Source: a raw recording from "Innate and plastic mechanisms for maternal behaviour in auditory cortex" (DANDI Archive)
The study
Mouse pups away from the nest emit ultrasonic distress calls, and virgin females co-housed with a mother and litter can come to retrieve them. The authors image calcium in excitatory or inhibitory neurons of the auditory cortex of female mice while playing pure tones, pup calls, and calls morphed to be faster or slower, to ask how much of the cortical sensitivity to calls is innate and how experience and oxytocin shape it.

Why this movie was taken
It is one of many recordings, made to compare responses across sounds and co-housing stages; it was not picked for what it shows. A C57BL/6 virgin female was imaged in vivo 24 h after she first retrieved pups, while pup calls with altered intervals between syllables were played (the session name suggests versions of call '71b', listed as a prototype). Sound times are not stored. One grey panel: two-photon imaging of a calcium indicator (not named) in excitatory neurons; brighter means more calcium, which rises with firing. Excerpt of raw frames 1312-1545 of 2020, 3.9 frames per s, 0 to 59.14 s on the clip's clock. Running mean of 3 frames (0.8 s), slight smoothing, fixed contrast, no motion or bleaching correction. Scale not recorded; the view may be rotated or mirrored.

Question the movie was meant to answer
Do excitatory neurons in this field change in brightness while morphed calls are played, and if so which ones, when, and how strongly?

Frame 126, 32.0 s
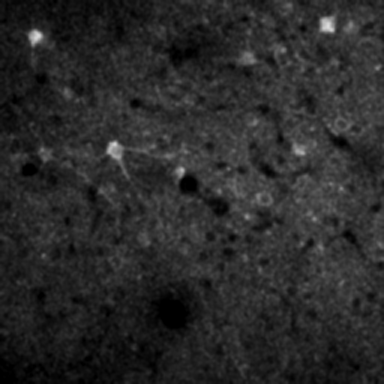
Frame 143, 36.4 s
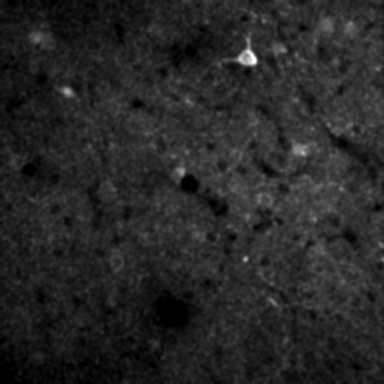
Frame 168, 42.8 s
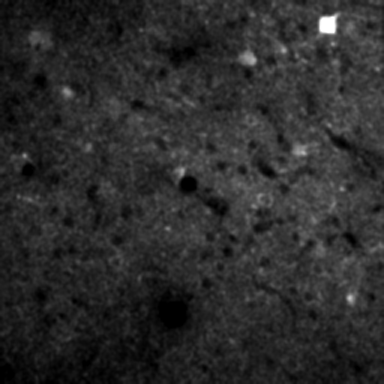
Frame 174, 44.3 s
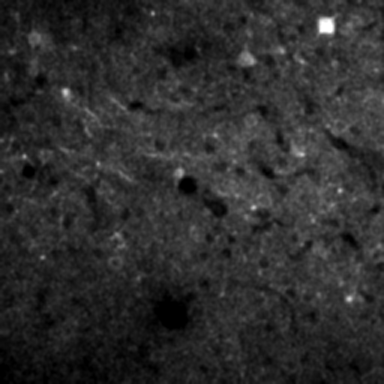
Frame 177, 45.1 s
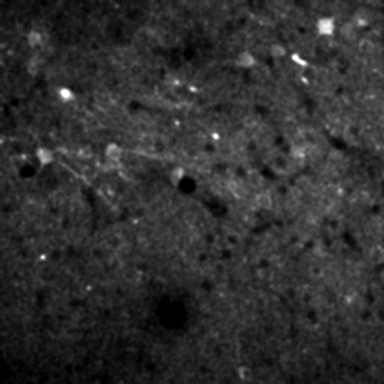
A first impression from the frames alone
A weaker version of the 44 s neurite pattern appears about 15 s earlier, without a somatic burst. Seen: at 28.7 s faint oblique segments and a small dot light up around the central-left neuron's position while its soma is essentially undetectable. The dot and the segment below and to its right lie at almost the same places as the dot and segment that brighten at 44.3 s, just before the somata at 45.1 s. A second small spot nearby is visible at 26.9, 28.7 and 30.2 s and again at 42.2 to 42.8 s. The notes treat the 44 s surge as a single event. Inference: the same dendrites or incoming axons may be recruited repeatedly, with somata following only when drive is strong enough. The alternative is that one neurite layer returns to focus through slow depth movement.

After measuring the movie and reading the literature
Same thin fibres light up twice, cell bodies silent
In the hearing cortex of a live mouse, part of a pattern of thin nerve fibres that lit up once together with nearby cell bodies had already lit up more weakly about 15 seconds earlier while those three cell bodies stayed dark, and a faint, partial match appears once in a second recording of the same spot.

What cannot be settled comes first: without a depth stack, sound times, traced cells or the rest of the raw recording, neither the identity of these fibres nor any drive onto the cell bodies is testable.

What is seen: at 44.3 s a patch of oblique lines and a dot lights up, and three somata follow. The first reader noticed a fainter copy at 28.7 s without those somata. That is correct for 1 earlier event. The two difference maps share six elements, five of six within 1 px in profile. In register they correlate at 0.22, displaced copies never exceed 0.10, and the earlier event beats 200 of 200 displaced templates searched over the movie. The three named somata are silent.

A second recording proves to be the same field. There the template has one best match, frame 220, r 0.20, again beyond 200 of 200 displaced templates, with central and left somata silent. It is partial: three segments contribute, the dot and arc do not, and with the strictest regression it clears the null only narrowly. One other-mouse control gives p 0.07, one same-mouse control 0.41.

Calcium or focus? Image shift and defocus maps explain 2.9% of the 28.5 s map, as in ordinary frames, and removing them leaves r 0.195. Frames with equal shift or vessel similarity lack the pattern. Yet a half-pixel shift accompanies the event and a single plane cannot exclude an axial step.

Could processing produce it? The 3-frame mean cannot copy a pattern across 15 s, but it blurs onset: undone, dot and lower-right segment show a quick rise and fall, the left segment does not. Fixed contrast saturates somata, not these lines. My baseline subtraction did produce one false match, frame 163. The excerpt limits counts.

Whose fibres? Some overlap the central and left cells' dendrites and brighten with them at other times; the upper streak and distal lower-right segment do not fit, and r stays 0.20 after removing dendrite maps. Isolated dendritic events were rare in V1 layer 5 (PMC6974354), so fibres of other cells are more likely; that is inference.

Two corrections: the 'second small spot' is the tail of a bright body peaking at 27.8 s, and it precedes both main-movie events but not the second-movie match. The somata following the fibres by 0.25-0.75 s is one event in a field-wide brightening.

The source paper could not be opened. Recurring neurite activity in cortex is expected; only this instance is new.

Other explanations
1. Brief axial step exposing another layer, about 20%. For: a -0.5 px shift accompanies 110-114, as at 173-174; dark-structure similarity of 113 to 172-175 is at the 98th percentile (0.14); vessel contrast correlates with template score (-0.34). Against: frames 111, 196, 211 with equal or higher similarity have template r -0.03, 0.10, 0.03; quiet frames 50 and 102 at the same shift give 0.04, -0.10; covariates jointly explain 18% and 113 remains 4.5 robust SD above; shift/defocus regression. A single plane cannot exclude it. 2. Local dendritic events in the central or left neurons without detectable somatic calcium, about 13%: overlap of left, right and proximal lower-right segments, and the same elements lighting with those somata at other times, are for it; the extra upper streak, the offset distal course and the persistence after dendrite regression (0.20) are against. 3. Neurites of the body at (85,145), nearly a soma-led event, about 5% (a special case of the best explanation's out-of-plane cell): it precedes both main-movie events by 3-4 frames (2 of 2) but is silent at frame 220, and was noticed after the fact. 4. Noise or chance alignment, about 2% in the main movie, perhaps 10% for the second-movie match alone.

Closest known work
Nearest opened: PMC6974354 (passages), V1 layer 5: almost all tuft events also seen in soma, about 3% of tuft events branch-specific, movement named as a cause of false local events. Same: dendritic versus somatic calcium in awake cortex; differs: area, layer, traced single cells, structural channel. PMC9233502 (passages): auditory-cortex L2/3, tuft but not basal dendritic sound responses change with fear learning; no recurring unidentified neurite pattern. PMC7318612 (passages): axial shifts of microns change signals from small structures; the main rival. PMC6664352 (passages): review of compartment signals. PMC8387235 (passages): same laboratory, photometry, not neurites. PMC5614559 (abstract only): sound-responsive thalamic axons in auditory cortex. Left as new: only this instance, a partly shared fibre pattern recurring in one field.

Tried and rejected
Link to sound onsets and correlation over all 2020 frames: not possible, no times stored and only 232 frames available. Depth covariates, shift/defocus maps and quiet image modes: tested, insufficient. Smaller template rises at 60-62, 106-108, 125, 228: left or central soma active, or pattern unclear; not counted. Frame 163: rejected as shared-baseline noise. Generic pair search in rec_15980944: top pairs at 9-10 frame lags produced by background subtraction; discarded. Body (85,145) as obligatory trigger: not supported by the second movie. A check crashed and a check returned nothing; redone as checks.

